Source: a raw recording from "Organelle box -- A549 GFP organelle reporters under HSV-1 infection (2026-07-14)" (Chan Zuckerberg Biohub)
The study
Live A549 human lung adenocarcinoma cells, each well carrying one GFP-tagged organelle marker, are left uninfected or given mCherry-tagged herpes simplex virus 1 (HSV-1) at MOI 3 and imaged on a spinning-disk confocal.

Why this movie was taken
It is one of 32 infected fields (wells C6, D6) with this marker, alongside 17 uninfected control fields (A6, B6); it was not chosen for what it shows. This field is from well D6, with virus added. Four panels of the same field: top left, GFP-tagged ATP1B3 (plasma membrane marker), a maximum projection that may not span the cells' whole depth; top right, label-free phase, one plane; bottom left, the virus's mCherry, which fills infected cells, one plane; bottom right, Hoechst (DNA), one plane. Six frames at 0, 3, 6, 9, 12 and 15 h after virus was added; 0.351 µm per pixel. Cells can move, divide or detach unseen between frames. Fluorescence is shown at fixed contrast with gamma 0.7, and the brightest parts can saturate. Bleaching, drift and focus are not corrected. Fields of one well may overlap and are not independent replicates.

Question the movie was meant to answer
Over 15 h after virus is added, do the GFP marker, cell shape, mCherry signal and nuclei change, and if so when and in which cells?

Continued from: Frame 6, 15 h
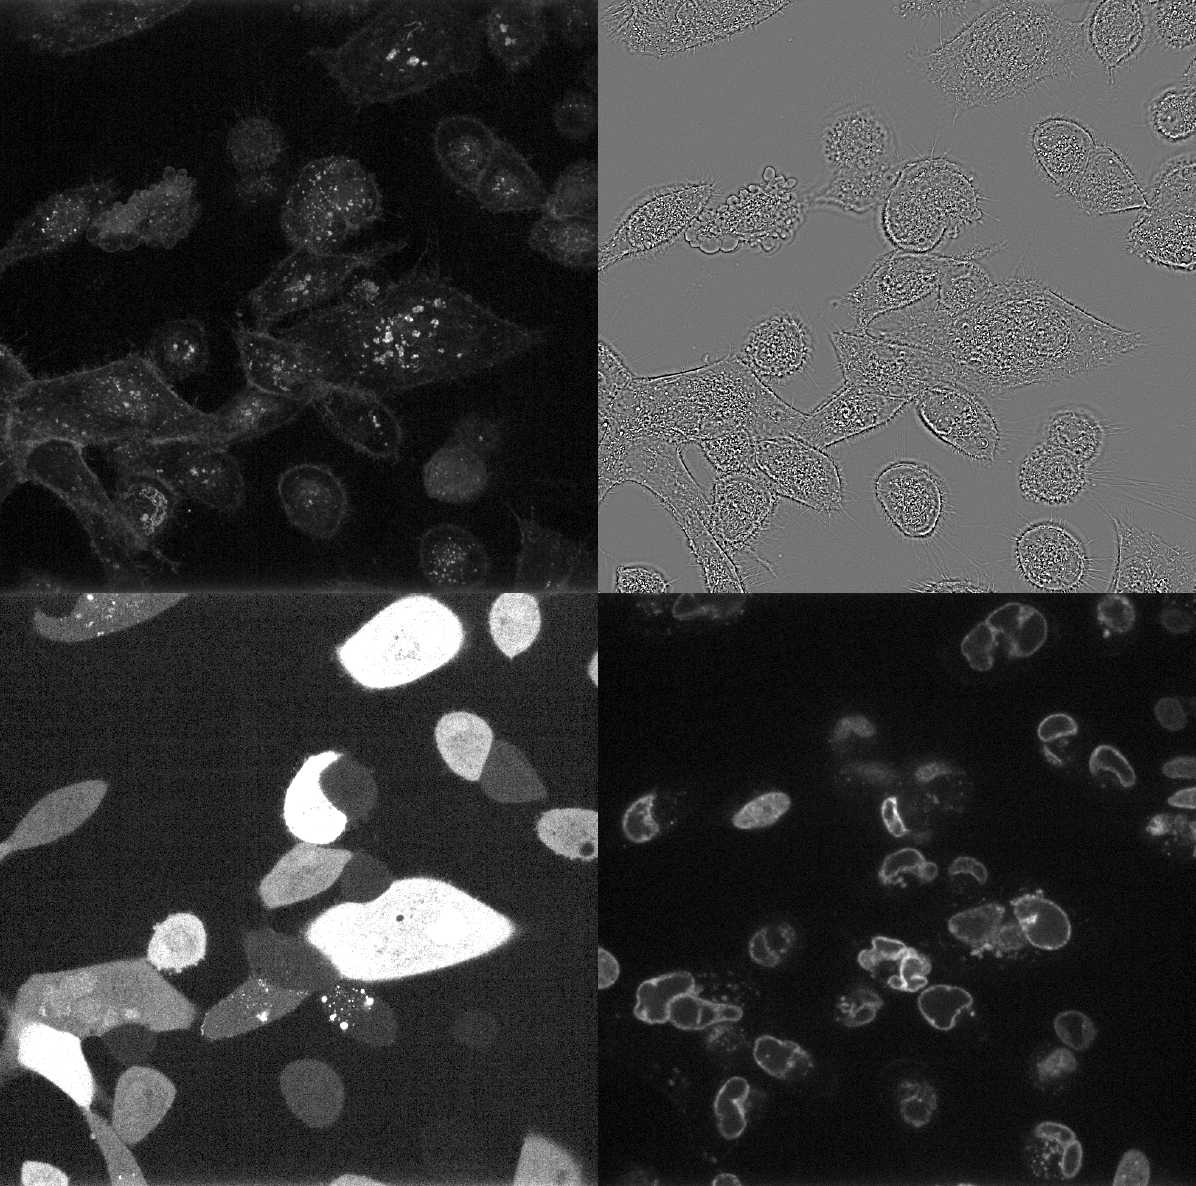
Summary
HSV-1 is known to deliver its genome to the nucleus, express genes in a cascade and replicate DNA in compartments that displace host chromatin. Here, the A549 cells began as a gapped sheet with ATP1B3 at edges and in puncta, and no cell made detectable mCherry at 0 or 3 h. Reporter was first visible at 6 h in at least three cells, then in about a dozen at 9 h, twenty at 12 h and twenty-five at 15 h, while early expressers kept brightening. Late newcomers show that some dark cells were lagging.

The earliest change was in the marker: ATP1B3 signal over the cells fell by about a quarter by 3 h and three quarters by 15 h, in reporter-dark cells as well. Puncta coarsened in strong expressers from 12 h. Cells elongated at 3 h, rounded by 6 h, sometimes before clear reporter, and had split into clusters by 9 h, probably through weakened adhesion and continued contraction. DNA rims around cleared nuclear interiors appeared in the first positive cells at 6 h and were common by 12 and 15 h, fitting viral replication compartments. Most cells remained attached, with no clear lysis.

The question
Largely answered for timing. The mCherry rise is clear: absent at 0 and 3 h, detectable from 6 h, and in most cells by 15 h. Three uninfected control fields checked alongside show no such rise; their cells stay flat, close their gaps and divide, and ATP1B3 keeps about three quarters or more of its signal. The marker loss, retraction and rounding here therefore go with the virus-treated well and are not explained by bleaching or time alone; two other infected fields, one from a second well, lose ATP1B3 similarly. Nuclear clearing is convincing at 12 and 15 h, mainly in positive cells, and almost absent from controls, although lobed nuclei existed at 0 h and the 6 h cases are few. Marker loss and shape change include cells without reporter, so they may be infected before reporter shows, or respond to something else in the treated well. Whether ATP1B3 is degraded, not replaced or partly missed by the projection is unknown. Three-hour gaps hide exact onsets.

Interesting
1. ATP1B3 falls well before mCherry appears. Host shutoff is a candidate, because HSV-1 vhs degrades about 30% of cellular mRNA per hour in fibroblasts (PMC7925104), but loss by 3 h would need fast turnover or active removal; pUL56 strips other proteins from the surface (PMC7539533). The fall is fairly certain, its cause is not. Test by surface and total ATP1B3 blots with vhs-null and UL56-null virus, UV-inactivated virus and proteasome or lysosome inhibitors.

2. The remaining ATP1B3 puncta enlarge near the nucleus in strong expressers, becoming fewer and some ring-like at 15 h. The pump subunit may collect on swollen endosomes or altered Golgi membranes. Enlargement is fairly certain, its identity is not. Test with EEA1, LAMP1 and TGN46 staining, plus surface labelling to measure internalisation.

3. A bright cell becomes a crescent around a dim round neighbour at 15 h. The two were already touching at 9 h, and the bright cell's nucleus was already small and at its outer side, so the nuclear position is not evidence of engulfment. This could be cell-in-cell engulfment, though mere overlap is possible. Confidence is low. Test with z-stacks and membrane dye, then ROCK inhibition, since entosis is driven by Rho/ROCK elsewhere (PMC12524069).

4. Some barely positive cells already have cleared nuclei at 12 and 15 h. Reporter brightness may therefore track infection stage poorly, perhaps because cells differ in mCherry synthesis. Confidence is moderate, because nuclear folding and focus can mimic clearing. Test by staining ICP4 and ICP8 and labelling new viral DNA with EdC, compared cell by cell with mCherry.

